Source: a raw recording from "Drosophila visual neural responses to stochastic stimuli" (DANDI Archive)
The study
The authors altered ion channel expression in single cell types of the fly motion-detection circuit, to ask how the timing of inputs to the direction-selective T4 (light edges) and T5 (dark edges) cells sets speed tuning. T4 receives excitation from Mi1 and Tm3 and inhibition from Mi4 and CT1.

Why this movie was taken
It is one of many recordings from flies with different manipulations. By its label (T4T5_GC6f_Mi1) this female is a genetic control: Mi1 driver, no manipulation. The optic lobe of the living fly was imaged by two-photon microscopy (930 nm); T4 and T5 express GCaMP6f, brighter when calcium rises. Left: fluorescence, fixed contrast. Right: dF/F against each pixel's 25th percentile in this clip, from -59.2% (black) to +536.4% (white), dim pixels damped. The clip is the first 780 of 12762 raw frames, 4 averaged per frame: 195 frames, 0-59.69 s at the stated 13 Hz (a series header says 3 Hz, taken as an error). Scale is not recorded; orientation may be rotated or mirrored. Visual stimuli were used, but what was shown in this clip is not stored. Frames appear already motion-corrected; 52 raw frames shifted over 8 px were moved back, so black margins and jumps may occur. Horizontal stripes or uniform flicker are probably stray stimulus light. Bleaching is uncorrected.

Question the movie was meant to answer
Does calcium in T4 and T5 change during the clip in this control fly, and if so where and when?

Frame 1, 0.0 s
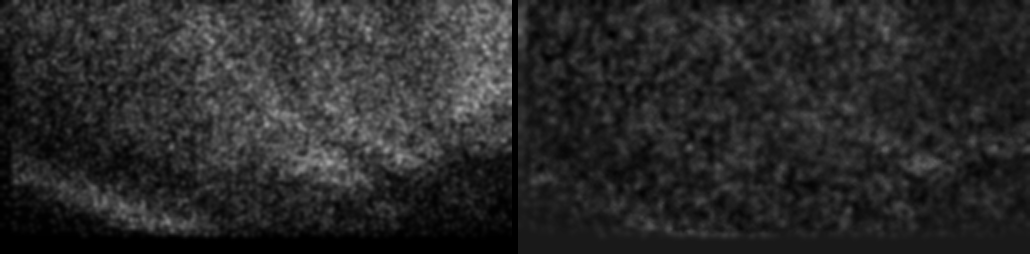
T4 and T5 neurons are the fly's first direction-selective cells: T4 signals moving light edges, T5 moving dark edges. T4 dendrites lie in the innermost medulla and T5 dendrites in the first lobula layer, and both send axons to the lobula plate, where four layers each prefer one direction of motion. A T4 cell compares inputs from neighbouring points in the eye. Mi1 and Tm3 excite it, Mi4 and CT1 inhibit it, and their relative timing should favour certain directions and speeds. When T4 or T5 depolarizes, calcium enters and GCaMP6f brightens. This control carries the Mi1 driver without a channel manipulation, so it should show how the unaltered circuit responds.

At the start the population appears close to rest. GCaMP6f gives a dim, grainy signal through a broad neuropil, probably the lobula plate, with somewhat stronger resting signal along its margin and at one side. A thin band beyond a darker gap may be another T4/T5 compartment, but its identity is uncertain. The dF/F is low nearly everywhere; one faint patch at the neuropil margin could be slight activity, noise or residual motion. No layer is clearly active, and single axon terminals cannot be resolved.

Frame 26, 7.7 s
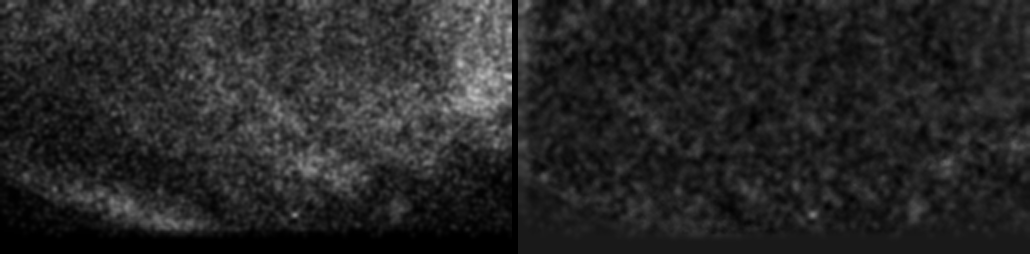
T4 and T5 show no clear population response over these eight seconds; most of the neuropil stays near baseline dF/F, so the cells there are either not being driven or responding too weakly to rise above the noise. The exception is the side that was already brighter at rest. It may be a cluster of T4/T5 cell bodies rather than neuropil, because these somata lie in the cortex beside the lobula plate (PMC6797552). From about 0.3 to 5 s its GCaMP6f signal is stronger and divided into two patches, with a small round profile, perhaps a single cell body, just outside. From about 5.5 s the profile and the patches fade, the whole tissue dims briefly around 7.1 s, and by 7.7 s the signal has partly returned.

Brain movement probably explains most of this. The patches and the round profile change together, dF/F rises mainly along edges, and the dimming affects every compartment at once. A visual response should look different. T4 and T5 keep the retinotopic order of the eye, so a moving edge would excite neighbouring columns in turn and the active zone would travel along the neuropil.

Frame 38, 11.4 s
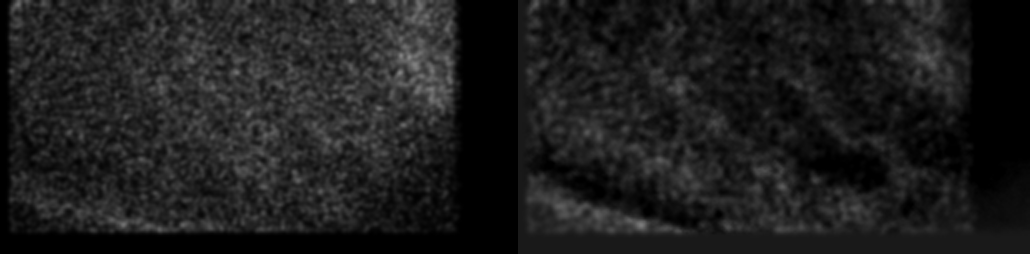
T4 and T5 show a weak, short rise from 8.3 to 9.8 s, before the brain itself moves and hides them. GCaMP6f brightens about 1.5-fold along a beaded arc that runs from the neuropil margin into the interior, and about 1.7-fold in the outer band. The brightest part of the arc shifts from the margin at 8.6 s to the interior by 9.8 s, as it would if neighbouring columns were excited in turn. In another control fly recorded the same way, the outer band also rises at 8 to 9.5 s, which makes a shared visual drive plausible. Refocusing must contribute, however, because the two-patch view and the round profile return at the same time.

By 10.2 s these structures fade, and by 11.4 s the tissue is dim, smeared and displaced sideways by nearly a tenth of the field. Dark dF/F strips now lie beside brighter ones along the band and margin, as expected from displaced neurites rather than inhibition. Muscle contraction, perhaps from proboscis or gut pumping, is a likely cause, though none is visible.

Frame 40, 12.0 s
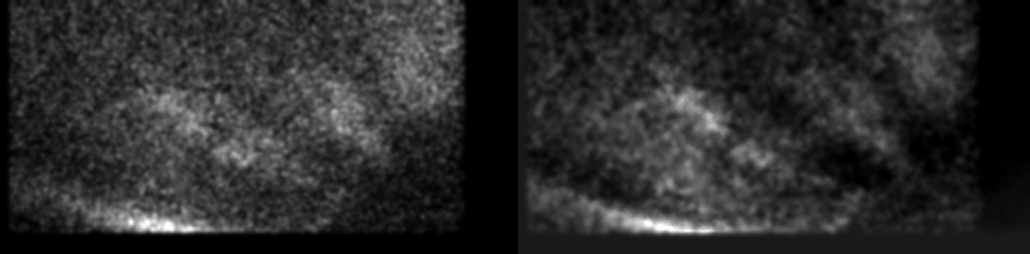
T4 and T5 begin a strong calcium response, although the brain is still out of place. At 11.7 s GCaMP6f brightens weakly in one patch near the neuropil margin and in another toward the bright end. By 12.0 s an elongated patch has appeared farther inside, dF/F has risen in the neuropil around it, and the outer band is about 2.5 times its usual brightness.

The timing argues that this is visual. In another control fly of the same genotype, recorded from the same starting point, activity starts at the neuropil margin at 11.4 s and moves inward by 12.0 s. All five other flies examined brighten within about a second of this moment. A moving edge that excites one column after another would produce this order. The sideways displacement is at its largest here, about a tenth of the field, and tissue returning to focus alters which neurites are seen, so the exact shapes cannot be trusted. Movement alone would not be expected to strike several flies on the same schedule.

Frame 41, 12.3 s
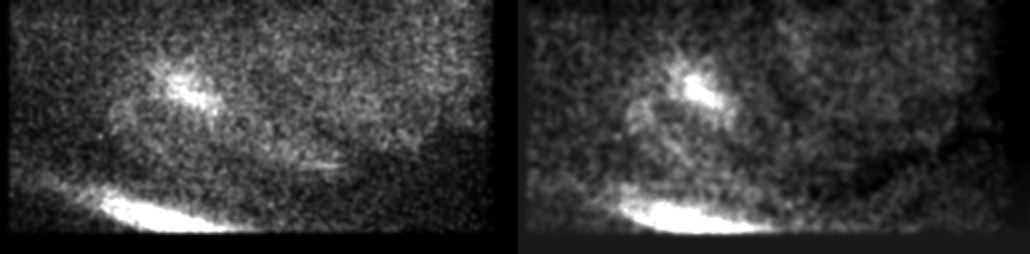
T4 and T5 now respond strongly in two places: a compact patch inside the neuropil, about three times its usual brightness, and the outer band, at least four times, since its core is clipped at the top of the range. Both rise within 0.3 s while the rest of the neuropil hardly changes, so this is not a whole-field change from stray light. In another control fly the neuropil patch and the outer band are active at this same moment, which supports synchronous calcium entry. The neuropil patch probably marks the axon terminals of the columns now being stimulated. The band could be a dendritic layer of the same cells, perhaps T4 dendrites in the innermost medulla, but its identity is not shown.

The tissue is also moving. The sideways displacement has partly relaxed, the two patches nearer the bright end have faded, and a faint loop-shaped profile appears beside the bright patch. Refocusing may exaggerate the band's brightness and change its outline, but it does not explain why other flies brighten now.

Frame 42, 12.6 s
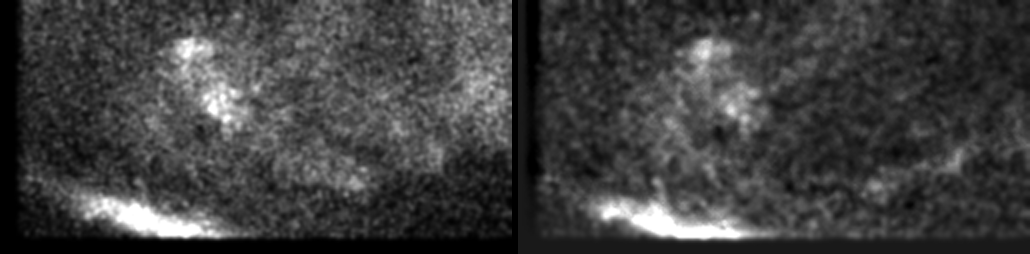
T4 and T5 activity is travelling through the neuropil. Within 0.3 s the compact patch has become two patches, and the active zone now reaches farther from the margin. This change of outline is what retinotopic cells should produce when an edge sweeps across the eye: calcium falls in columns the edge has passed and rises in those it has just reached. Another control fly shows the same inward travel at this time. The background outside the tissue has also about doubled since the first nine seconds, probably light from a brighter stimulus screen. A light edge is therefore a good guess, and T4 rather than T5 would be the likely responder.

The outer band has thinned, although its core still reaches the top of the dF/F range. The neuropil end that was bright at rest is visible again with dF/F near baseline, so that is resting fluorescence returning as the displacement eases. The thin dF/F line along the nearby margin fits imperfect realignment, and displacement must still distort the patch shapes.

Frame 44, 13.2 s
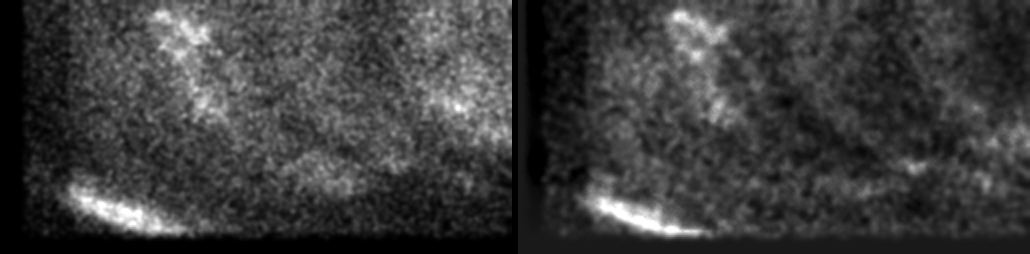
T4 and T5 activity keeps moving inward. Between 12.6 and 12.9 s one of the two patches brightens while the other dims almost in place, and by 13.2 s the active zone lies still farther from the outer band, with the inner patch opened into a branched shape. Successive columns taking over from one another would do this, as terminals behind a moving edge clear their calcium while those ahead fill. In another control fly the active zone likewise reaches the far part of the neuropil by 12.9 s. The sideways displacement is now mostly corrected, so sliding tissue explains less of the travel than it did at 12.0 s, though tilt or depth may still shape the branched outline.

The outer band shrinks and dims over the same 0.6 s but remains about three times its usual brightness, as calcium is cleared or as the drive moves on. The dF/F line along the neuropil margin lengthens, then breaks into spots, as displaced edges would. The patches follow an oblique strip that could be one lobula plate layer, but no layer can be named.

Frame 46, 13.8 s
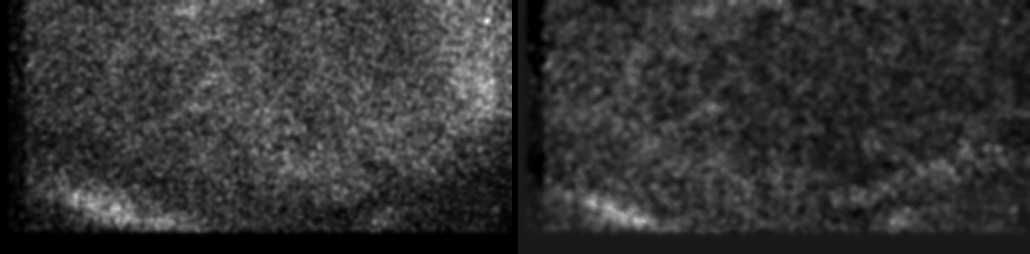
T4 and T5 finish a response of about two seconds as its active zone leaves the far side of the imaged neuropil. By 13.5 s the branched patch has faded and its neighbour has shrunk to a spot; by 13.8 s both are almost gone. Between 12.0 and 13.5 s the active zone crossed more than a third of the field's shorter side. Calcium clearance in columns the edge has passed probably explains the loss, and another control fly ends its response at nearly the same time.

The outer band dims roughly in place but is still nearly twice its usual brightness; its abrupt end at 13.5 s is only the edge of the shifted image. The diffuse background does not return to its starting level. It stays higher by a similar amount in dim tissue and outside the tissue, so it is probably light from a brighter screen rather than raised calcium. The faint dF/F line along the margin suggests realignment is incomplete.

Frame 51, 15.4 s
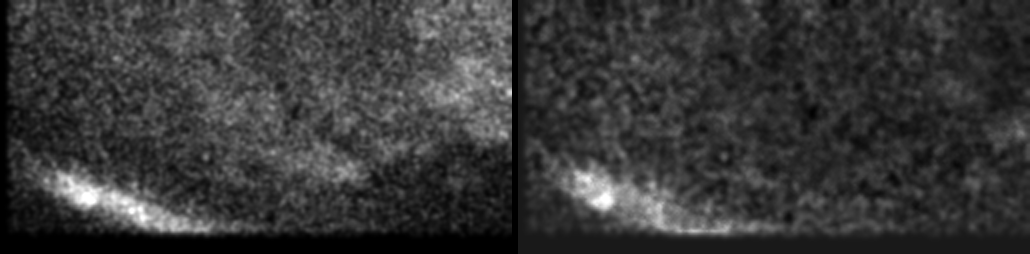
T4 and T5 neurites in the outer band brighten a second time, while the neuropil stays quiet. Until 14.8 s the band fades to about 1.3 times its usual level, and dark dF/F strips beside it and along the neuropil margin at 14.2 to 14.5 s show some displacement. Between 14.8 and 15.4 s the band then rises to more than three times its usual level. Its width changes only modestly and it shifts by little, so calcium entering the same neurites is a good reading. GCaMP6f can rise this fast.

Two other control flies of this genotype show no matching rise in their outer band, so this is less likely to be locked to the stimulus than the response at 12 s. The screen still appears bright, and dendrites may be driven irregularly under it, or this fly's own movement may contribute. The neuropil margin sharpens and the bright end becomes patchy in the same step, so a small depth change is not excluded. The neuropil interior stays near baseline, so the axon terminals in view do not take part.

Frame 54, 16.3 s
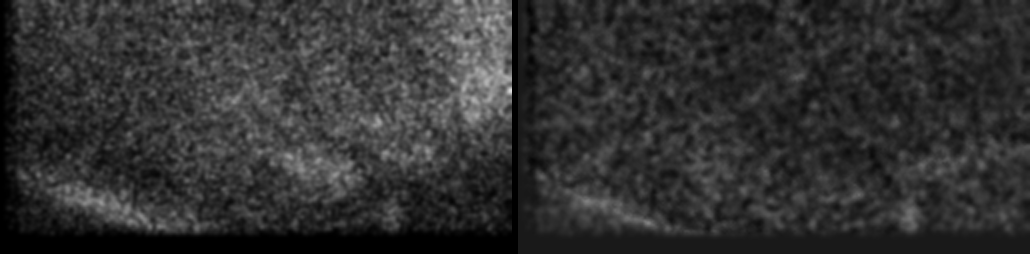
T4 and T5 lose most of the raised signal in the outer band within about 0.6 s, which fits calcium being cleared from these neurites. The band stays bright through 15.7 s, falls to about twice its usual level by 16.0 s and is only modestly above baseline at 16.3 s. Its width hardly changes until 16.0 s and then narrows, so most of the fall happens within nearly the same outline. GCaMP6f can decay this fast.

Some movement accompanies the fall. The dF/F zone on the band's neuropil side disappears, leaving a thin line, and a small compact profile appears outside the neuropil margin at 16.0 s and persists, perhaps a cell body like the round one seen earlier, while the bright end changes shape. A slight change of depth may therefore add to the dimming. The neuropil interior stays near its level before the band rose, so the terminals in view remain quiet.

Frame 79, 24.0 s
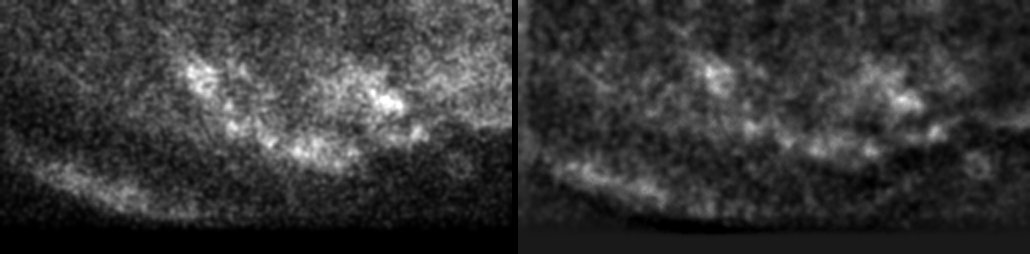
T4 and T5 respond again as the stimulus light falls. First the outer band flickers alone, reaching about twice its usual level at 17.2 and 17.8 to 18.5 s and less at 21.5 s, while the neuropil stays quiet. From 22 to 23.4 s the background outside the tissue drops, probably because the screen darkens. At 23.7 s patches light up at the neuropil margin, and by 24.0 s a beaded arc runs from the margin into the interior, with a separate strong patch toward the bright end. These rise two to two and a half times, while the band rises only about 1.5 times.

Another control fly starts at the margin and moves inward in the same seconds, so calcium entry into terminals of successive columns, driven by a dark edge, is the best explanation. T5 would then be the likely responder. The beaded arc resembles terminals within one lobula plate layer, with the separate patch perhaps in another, but neither layer can be named. A faint ring outside the margin, probably a cell body whose nucleus excludes GCaMP6f, and dark dF/F beside the margin show that the tissue has also shifted slightly.

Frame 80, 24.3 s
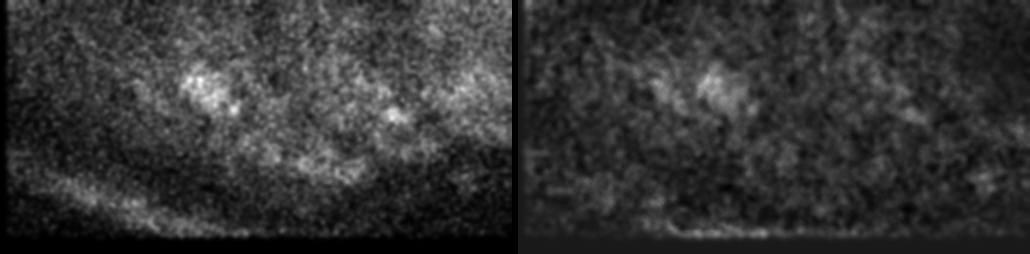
T4 and T5 activity leaves the neuropil margin within 0.3 s and continues inside. Along the margin the arc falls toward baseline dF/F, the strong patch toward the bright end shrinks to a small spot, and the outer band drops to near baseline. The patch inside the neuropil stays more than twice its usual brightness and broadens, with faint dF/F beside it. Calcium is thus probably clearing from columns the edge has passed while columns farther along are still excited, the same margin-to-interior order as in the response near 12 s. In another control fly the active zone is also moving inward at this moment.

The tissue has moved a little too. The likely cell body and the remaining patches have shifted toward the outer side by unequal amounts, and the ring has blurred, so a small change in depth or tilt adds to the altered shapes. The bright dF/F line at the image border is only an edge of the shifted image.

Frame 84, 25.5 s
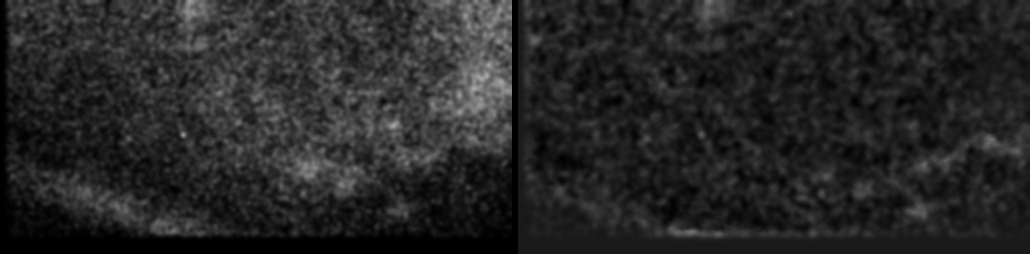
T4 and T5 end this response as the active zone reaches the far interior of the neuropil and fades. At 24.6 s the last patch is still nearly twice its usual brightness and has become a compact head with a side arm, farther from the margin than before, while the spot toward the bright end is lost. By 24.9 s both head and arm have nearly gone. The whole sweep takes about a second, and another control fly completes a similar inward sweep by 24.9 s. Successive activation followed by rapid clearance of calcium accounts for the moving shape, although different depths of the arbors may also have passed through focus.

Movement continues after the signal falls. The thin dF/F line along the margin near the bright end persists and shifts, and the likely cell body outside it fades, then a similar compact profile reappears by 25.5 s in a different place. A faint patch deeper in the neuropil by 25.5 s could be weak activity or another displaced neurite. The outer band settles near baseline.

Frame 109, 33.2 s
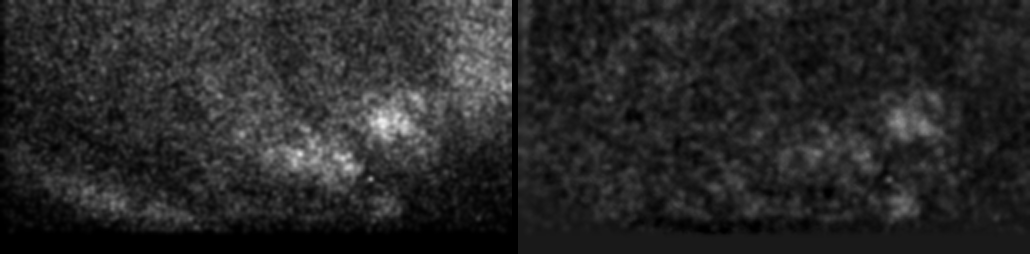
T4 and T5 stay near resting calcium until 32.0 s, then two neighbouring parts of the neuropil beside its margin brighten. During the quiet stretch the brain shifts between two recurring views. In one, the small round profile, probably a cell body, lies outside the margin (25.5, 28.0 and 30.8 s); in the other it is missing and the margin is sharper (26.8, 29.5 and 32.0 s). Neither view brings a large rise in the neuropil, so switching between them does not by itself create bright patches.

The brightening begins at 32.3 s and builds over several frames, reaching about 1.6 times the usual level in the margin patch and 2.1 times in its neighbour by 32.9 s, then holds through 33.2 s. The tissue moves only slightly meanwhile, so calcium entering a group of T4/T5 terminals is the better explanation. The background light has not yet changed, and other flies are still mostly quiet, so whether the screen drives this is unclear. Dark dF/F along the image border and a fainter outer band show that a small focus change also contributes.

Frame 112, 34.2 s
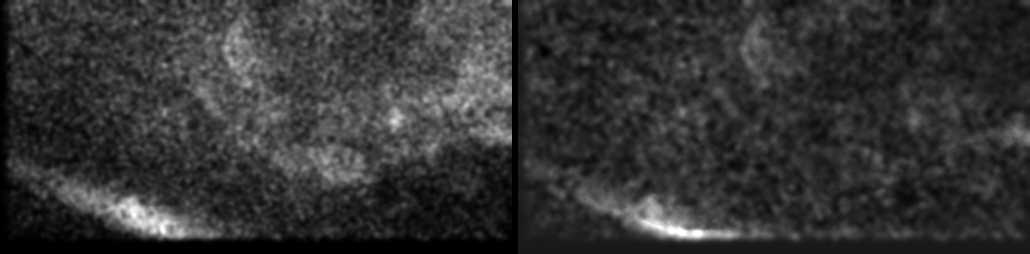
T4 and T5 now respond deep in the neuropil and in the outer band. An elongated patch emerges deep inside at 33.5 s, doubles its usual brightness at 33.8 s and opens into a faint crescent by 34.2 s, while the band rises to nearly three times its usual level. The background light climbs over the same frames, probably as the screen brightens again. In another control fly activity also starts at the far interior and its outer band peaks at 33.5 to 34.2 s, and other flies respond within the same second. A light edge entering from the opposite side to the one near 12 s would explain this start, and T4 is again the likely responder.

The earlier margin patches persist at first. The one toward the bright end contracts to a compact spot by 33.8 s and is faint by 34.2 s, while its neighbour keeps a roughly similar oval shape as it dims. The probable cell body outside the margin disappears, so some depth change adds to these shapes. The band's most intense dF/F follows the shifting image border, which exaggerates its rise.

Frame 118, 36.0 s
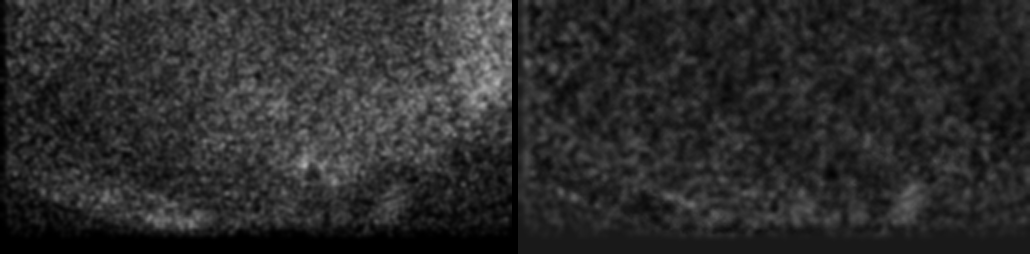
T4 and T5 activity travels from the interior to the neuropil margin, the reverse of the responses near 12 and 24 s. The crescent deep in the neuropil disappears at 34.5 s as weaker signal appears nearer the margin, and by 35.1 to 35.4 s a beaded cluster at the margin is more than twice its usual brightness. It fades at 35.7 s and is gone by 36.0 s. Two other flies show the same interior-to-margin travel in these seconds. An edge now moving the opposite way across the eye would explain the reversal, with calcium filling and then leaving terminals of successive columns.

The outer band fades in steps, also as calcium clearance would predict, though its changing outline includes movement; the thin dF/F line left there is mostly the shifted image border. Fine oblique strands appear between the band and the cluster at 35.1 s. They are probably neurite bundles, either filling with calcium or entering focus, since the tissue is displaced along its depth or height in these frames. As the displacement eases, the probable cell body reappears outside the margin.

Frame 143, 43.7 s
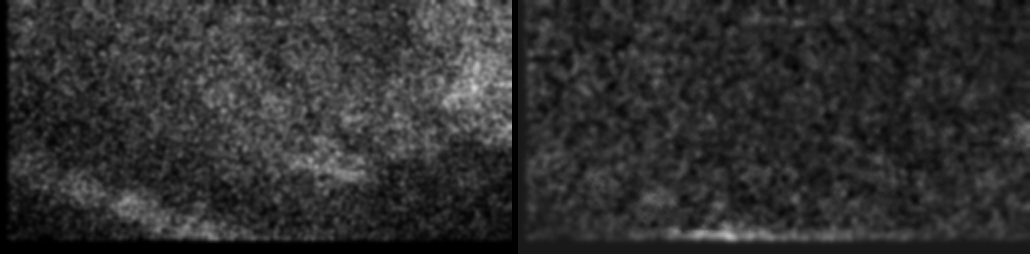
T4 and T5 mostly stay quiet over these eight seconds, apart from two flashes in one patch at the neuropil margin. At 40.9 s this patch reaches about 1.7 times its usual brightness and at 43.1 s about 1.5 times, each time mainly for a single frame. A few terminals taking up calcium briefly could do this, but the patch also sharpens when the brain shifts, so focus may contribute. No sweep through the neuropil accompanies either flash.

The background stays raised by a similar amount in dim tissue and outside the tissue, as it did from 13 to 22 s, so the screen is probably bright again and this is not resting calcium. The brain keeps shifting between its two recurring views. The probable cell body lies outside the margin at 36.0, 38.5, 40.0 and 42.5 s, and is missing at 37.2, 41.2 and 43.7 s, when the margin is sharper. The band looks bright at 43.7 s with dF/F mostly near baseline, so this is largely resting GCaMP6f in focus. The strong dF/F line where the band is cut off follows the shifted image border.

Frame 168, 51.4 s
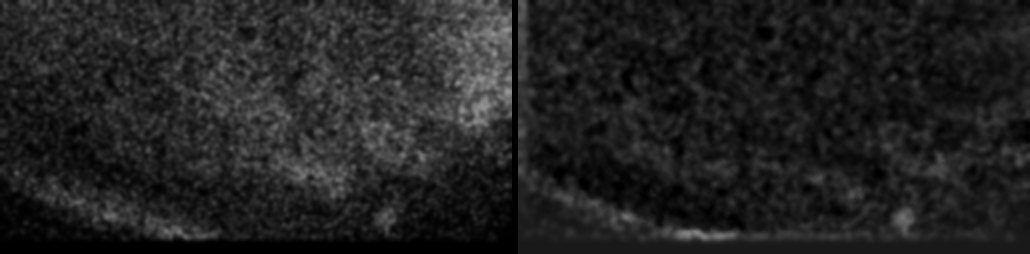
T4 and T5 respond at the neuropil margin from 46.8 to 48.0 s, as the background light falls. The patch toward the bright end rises first, to more than twice its usual level by 47.1 s; the margin patch follows, with peaks near twofold at 47.1 and 47.7 s, and both are almost at rest by 48.6 s. Four other flies brighten between 46.5 and 47.7 s, and in another control fly the active zone travels from the interior to the margin. A dark edge moving in the same direction as the light edge at 34 s is the likely cause, which would make T5 the main responder. The outer band takes almost no part.

Movement adds to the picture. At 47.4 s the outer band has shifted toward the neuropil, leaving a dark strip outside it, and at 51.4 s the polarity is reversed, which suggests an outward shift rather than inhibition. The probable cell body is clear from 46.8 to 47.4 s, missing at 49.5 s and back from 50.2 s, so the brain goes on switching between its recurring views.

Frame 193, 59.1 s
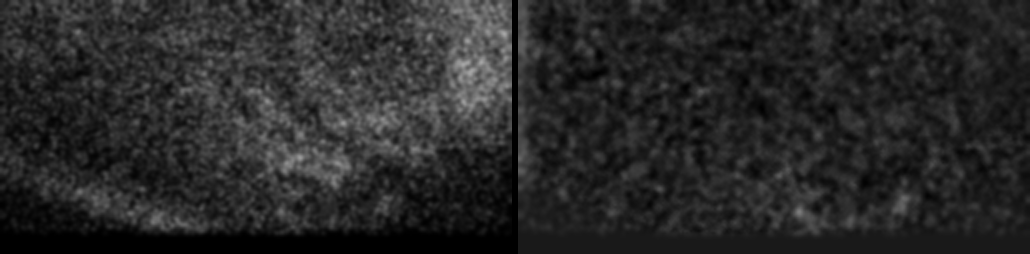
T4 and T5 stay near resting calcium for most of this interval, then give a brief local rise at 57.8 s. GCaMP6f brightens about 1.5-fold at the neuropil margin and in a neighbouring patch toward the bright end that trails into a curved strand. The patches are near rest at 57.5 s, weaker by 58.2 s and gone by 59.1 s. The brain was displaced sideways at 56.3 to 56.6 s but is back within a small distance by 56.9 s, and the probable cell body keeps almost the same place from 57.5 to 57.8 s. Calcium entering a few terminals and then being cleared is therefore the better reading, although a slightly different depth cannot be excluded. The outer band does not rise.

By 58.5 s the signal has changed to a fainter, broader pattern along the margin with a sharper bright end and a round profile in another place, which is more like the refocusing seen in the first seconds. The background light has hardly changed at 57.8 s, so no edge need have arrived, and this rise is not clearly tied to the stimulus.

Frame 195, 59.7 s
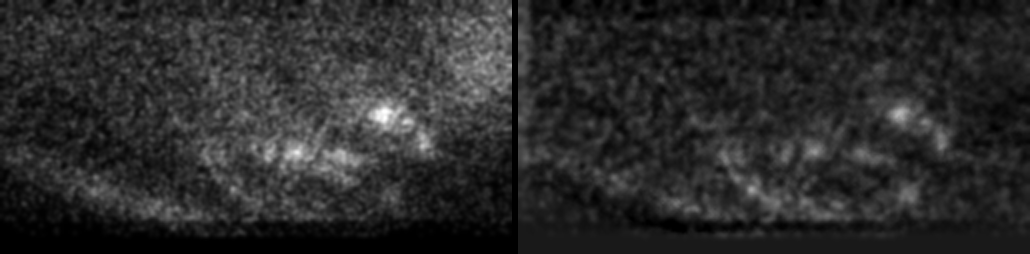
T4 and T5 begin another response as the clip ends. A patch toward the bright end trailing into a curved strand and a beaded row along the neuropil margin rise weakly by 59.4 s; by 59.7 s they reach about 2 and 1.7 times their usual level. The start at the margin, and the interval of about 48 s since the response near 12 s, suggest that the same stimulus sequence is beginning again. Other flies also brighten at 59.1 to 59.7 s, and two of them start near the margin as they did near 12 s, so calcium entry is the likely main cause. The outer band has not risen, but near 12 s it followed the first margin patch by a fraction of a second, so its silence here is not informative.

The tissue has also moved a little. A dark dF/F strip opens along the image border, and a thin curved process, probably a neurite bundle, appears between margin and band with fine strands beside the patches. The probable cell body stays nearly in place. The clip stops before any travel or decay could be seen.

